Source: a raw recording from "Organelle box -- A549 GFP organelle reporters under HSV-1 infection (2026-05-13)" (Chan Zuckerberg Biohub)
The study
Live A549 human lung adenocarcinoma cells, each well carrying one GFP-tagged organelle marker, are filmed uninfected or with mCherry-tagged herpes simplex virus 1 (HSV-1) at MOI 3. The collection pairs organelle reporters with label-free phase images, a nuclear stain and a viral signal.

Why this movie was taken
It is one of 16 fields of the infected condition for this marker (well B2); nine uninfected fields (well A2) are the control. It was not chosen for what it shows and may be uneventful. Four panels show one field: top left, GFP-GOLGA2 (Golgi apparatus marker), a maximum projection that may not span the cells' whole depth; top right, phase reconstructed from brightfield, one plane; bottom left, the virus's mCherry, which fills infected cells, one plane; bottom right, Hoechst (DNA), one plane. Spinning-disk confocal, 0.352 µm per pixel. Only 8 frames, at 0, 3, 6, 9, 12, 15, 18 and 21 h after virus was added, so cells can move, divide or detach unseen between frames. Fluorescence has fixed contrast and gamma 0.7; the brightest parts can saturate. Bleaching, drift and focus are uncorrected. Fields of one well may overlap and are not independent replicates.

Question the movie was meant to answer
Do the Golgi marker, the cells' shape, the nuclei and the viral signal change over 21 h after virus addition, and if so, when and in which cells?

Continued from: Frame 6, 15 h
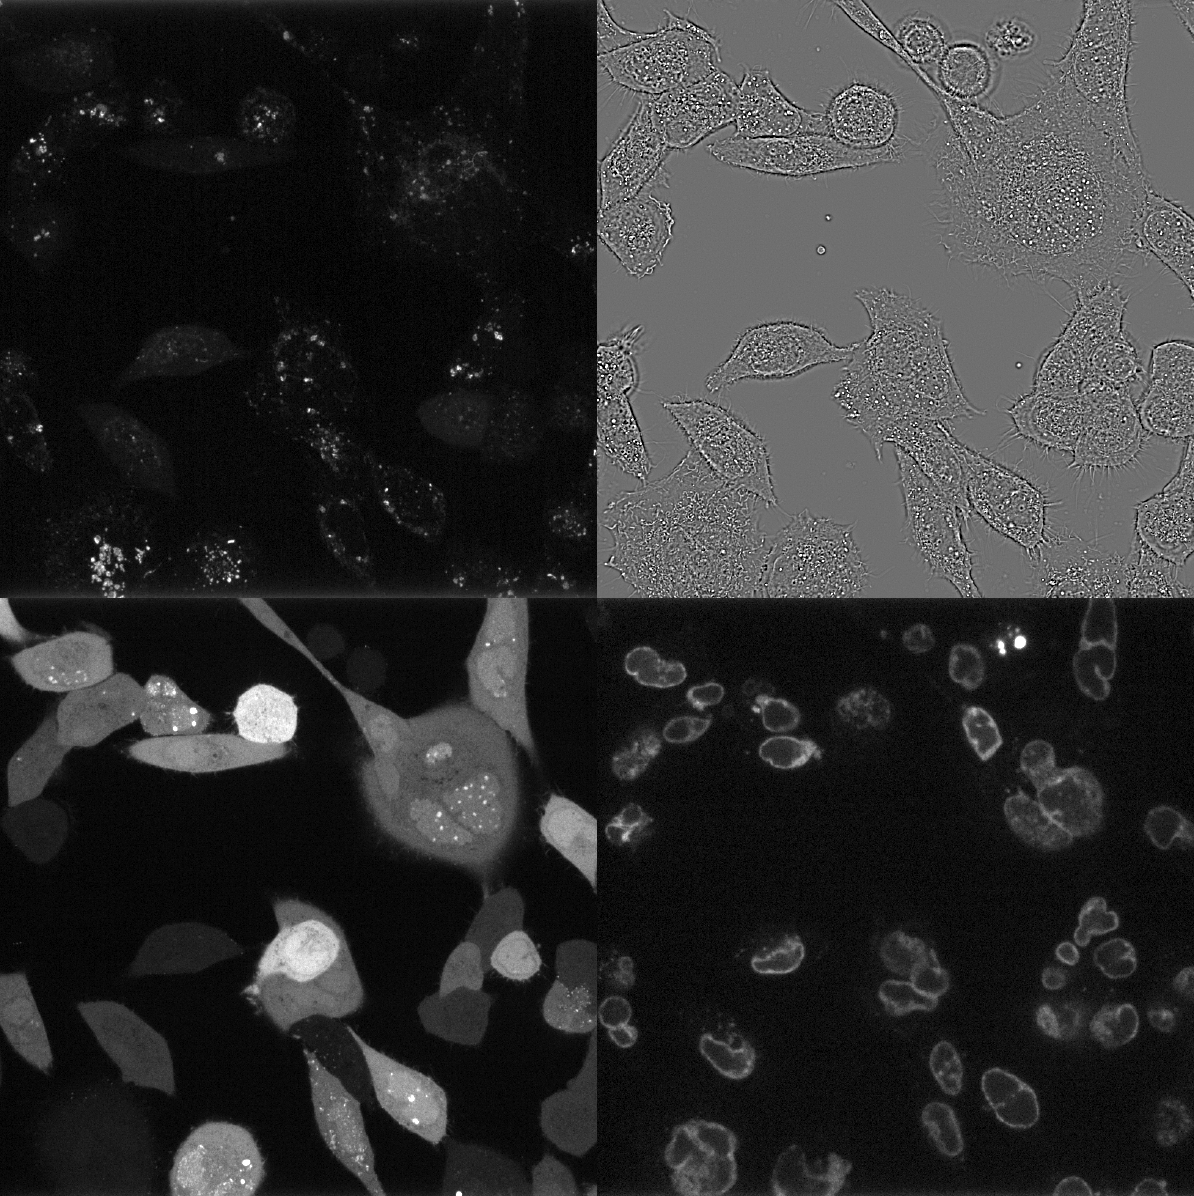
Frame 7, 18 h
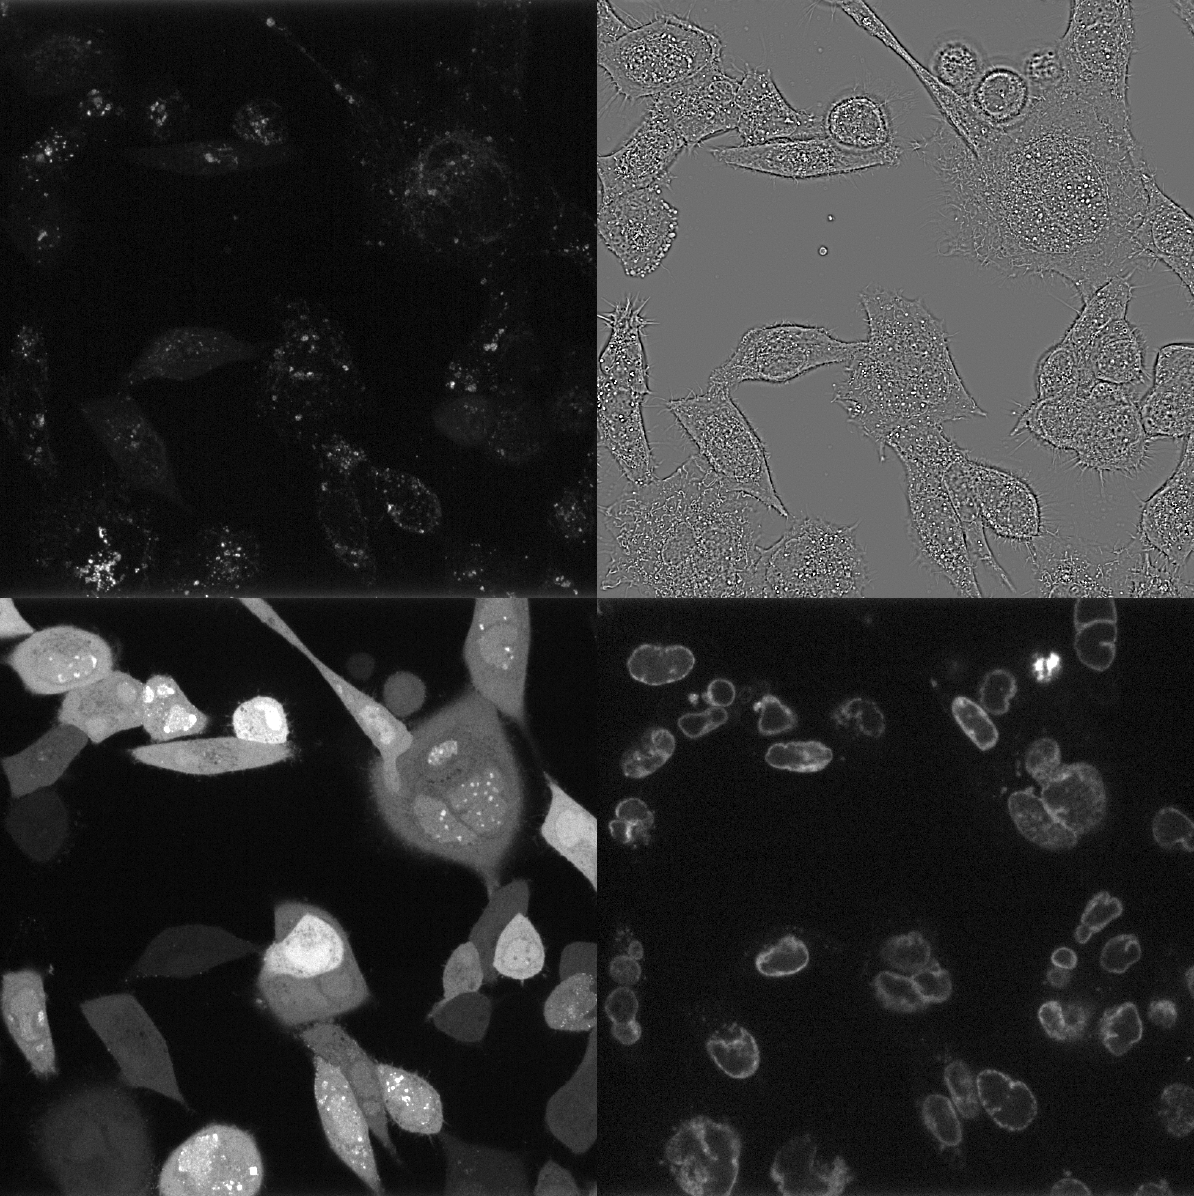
The spindle cell beside the three-nucleus body is still separate: it is now distinctly brighter, with a sharp border, so the faded edge at 15 h was probably its own mCherry passing through the same level, not joining the syncytium.

Viral expression keeps reaching laggards. The nearly dark cell between two bright elongated neighbours is now clearly positive, from late expression or perhaps virus released nearby. The multilobed cell's mCherry has roughly tripled above background since 15 h, confirming that the cell whose nucleus and Golgi changed earlier is infected. Its GM130 stays in irregular clumps with scattered pieces. The rounded polygonal cell's Golgi pieces have dimmed by about half, with fine puncta among them.

In advanced cells, nuclear foci have enlarged into broad patches, notably in one cell of the group beside the polygonal cell and in that cell itself, perhaps as viral assemblies or reporter aggregates merge. In the three-nucleus body, fine GM130 strands now partly ring the nuclear cluster, suggesting membranes are organised around shared nuclei. Some cells remain dim despite rim-stained nuclei, so reporter level does not track nuclear remodelling. Most cells remain attached.

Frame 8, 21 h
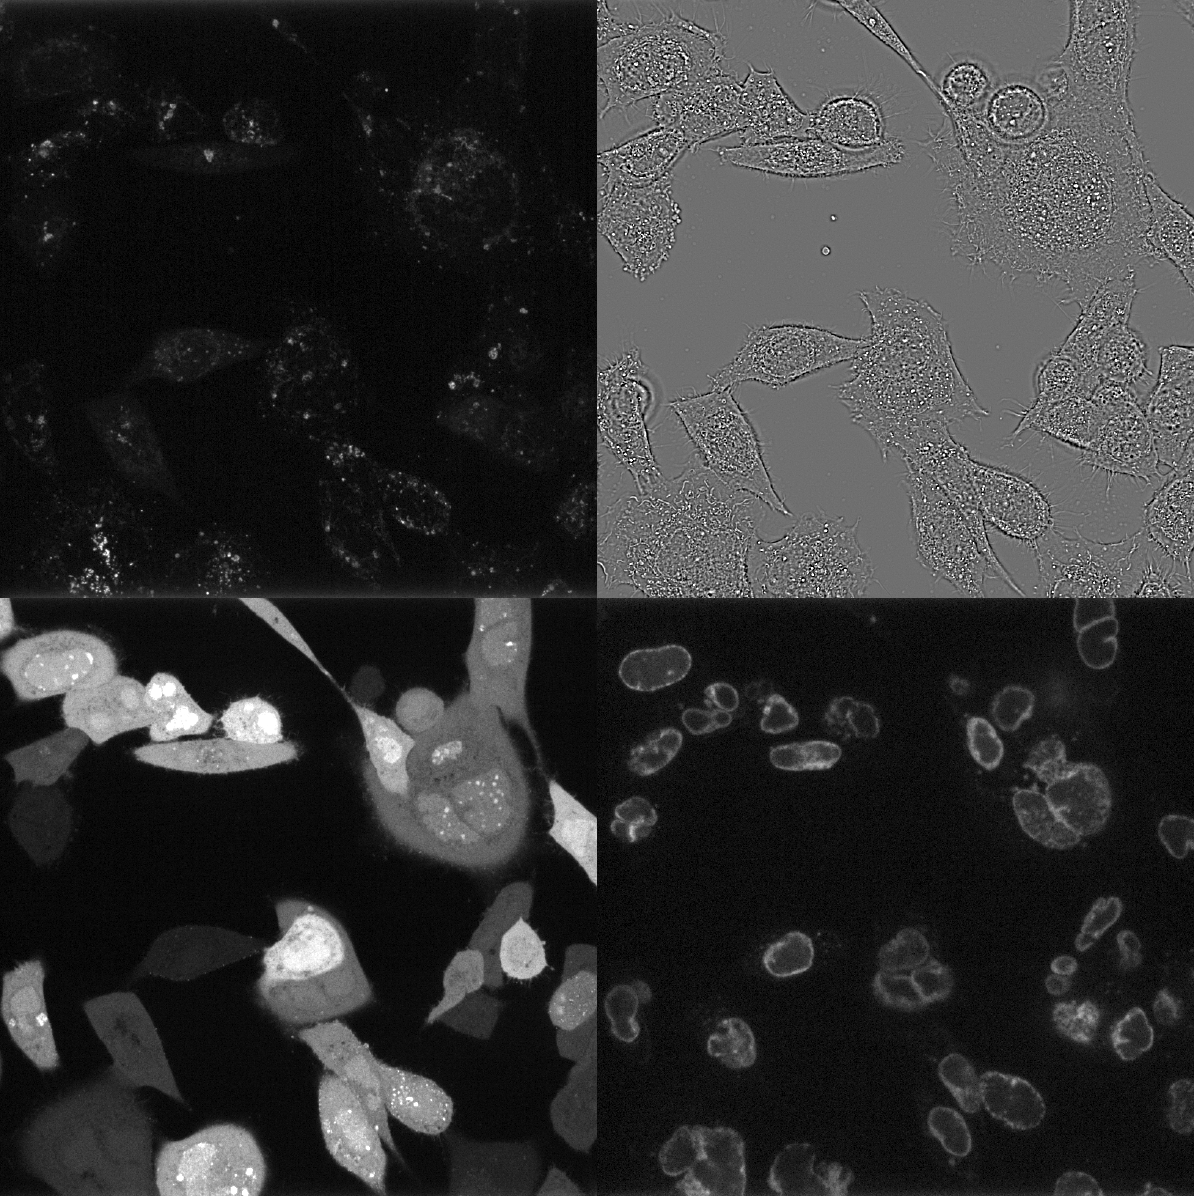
Infection is now advancing mostly within cells already expressing virus. The late-expressing cell between two elongated neighbours has risen sharply, nearly matching one of them; its own expression explains this, but fusion is possible because the border between them is now faint. The multilobed cell, by contrast, has brightened only slightly since 18 h, while its nuclear lobes remain hollow with Hoechst-stained rims.

That cell's GM130 clumps have loosened into smaller pieces, so its Golgi keeps dispersing although its reporter has nearly levelled off. GM130 is also dimmer and finer in many other cells. Uninfected fields lose less of their brightest GM130 signal, so bleaching alone is unlikely to explain this; dispersal or marker loss probably adds to it. Dispersal is not universal: the positive cell lying along the polygonal cell and the dim cell at the sheet's edge each hold a compact GM130 patch. In the three-nucleus body, the perinuclear strands persist and still outline much of the nuclear cluster, so that arrangement has lasted at least 3 h.

The spindle cell has shortened, drawing its long process to a thread, yet it remains distinct from the syncytium. The condensed nucleus among the rounded cells has gone from the plane, and only a faint remnant of its cell is left, probably through detachment or disintegration, but most cells remain attached at 21 h.

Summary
HSV-1 uses the host nucleus to express and copy its genome, and these cells entered that programme out of step. At 3 h mCherry was only a trace, chiefly in the cell that became brightest; five cells were clearly positive at 6 h, about half of measured nuclei lay in positive cells at 9 h and about 85% at 12 h. The multilobed laggard became positive at 15 h. In other work, onset also varies between cells by more than 3 h [PMC5671993]. DNA-poor cavities appeared in two nuclei at 3 h and spread, with Hoechst increasingly confined to rims, probably because replication compartments displaced host chromatin [PMC5378911]. Mostly compact juxtanuclear Golgis broke into clumps and then puncta, widely by 12 h, as described for HSV-1 elsewhere [PMC7948757]; the altered microtubule or Golgi organisation that may drive this is not labelled here. Many cells contracted between 3 and 9 h, and several respread. Two pairs of neighbours probably fused by 9 h. Most cells remained attached at 21 h.

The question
Largely answered: all four features change, and none changes in the same way in three uninfected fields from one other well. Viral signal rises from 3–6 h in nearly every cell, unevenly. Nuclei with clearly hollow centres go from none at 0 and 3 h to about a fifth at 6 h and about half at 18 h, against at most a tenth in controls. The Golgi fragments in many cells between 6 and 15 h, while control Golgis stay mostly compact; the brightest signal falls about 60%, against 18–33% in controls, so bleaching explains only part. Cells cover less of the field between 3 and 9 h here and in two other infected fields, whereas control cells spread. Timing does not track mCherry level cell by cell: the polygonal cell's Golgi stayed clustered while very bright, and the multilobed cell's nucleus and Golgi changed while its signal was barely detectable. Some cells had scattered or diffuse GM130 at 0 h, as some control cells do, and with one well per condition, handling differences cannot be excluded.

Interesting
1. Chromatin remodelling is partly uncoupled from mCherry. The elongated cell beside the central trio has a rim-stained nucleus at 12–21 h but stays dim, and the multilobed nucleus hollows before its signal is clear. Replication may proceed with weak reporter expression, or stress may alter chromatin, although such nuclei are rare in controls. ICP8 staining with viral DNA labelling, after imaging the same cells, would test it.

2. Fusion appears selective. By 9 h two adjoining positive cells became one evenly labelled three-nucleus body, and in the central trio the two outer cells became one two-nucleus body, while the brightest cell between them stayed sharply bounded to 21 h. Fusion is fairly likely in both; the persistent border could mean poor glycoprotein contact, or one cell lying over or inside another. Membrane labelling, z-stacks and gB-deficient virus could distinguish these.

3. Golgi dispersal has exceptions. Two infected cells with only diffuse GM130 and a few puncta at 9 h gained a compact patch from 12 h and kept it to 21 h as mCherry rose, strongly in one and little in the other. The patch could be a gathered Golgi or aggregated marker; a second Golgi marker such as TGN46 would tell.

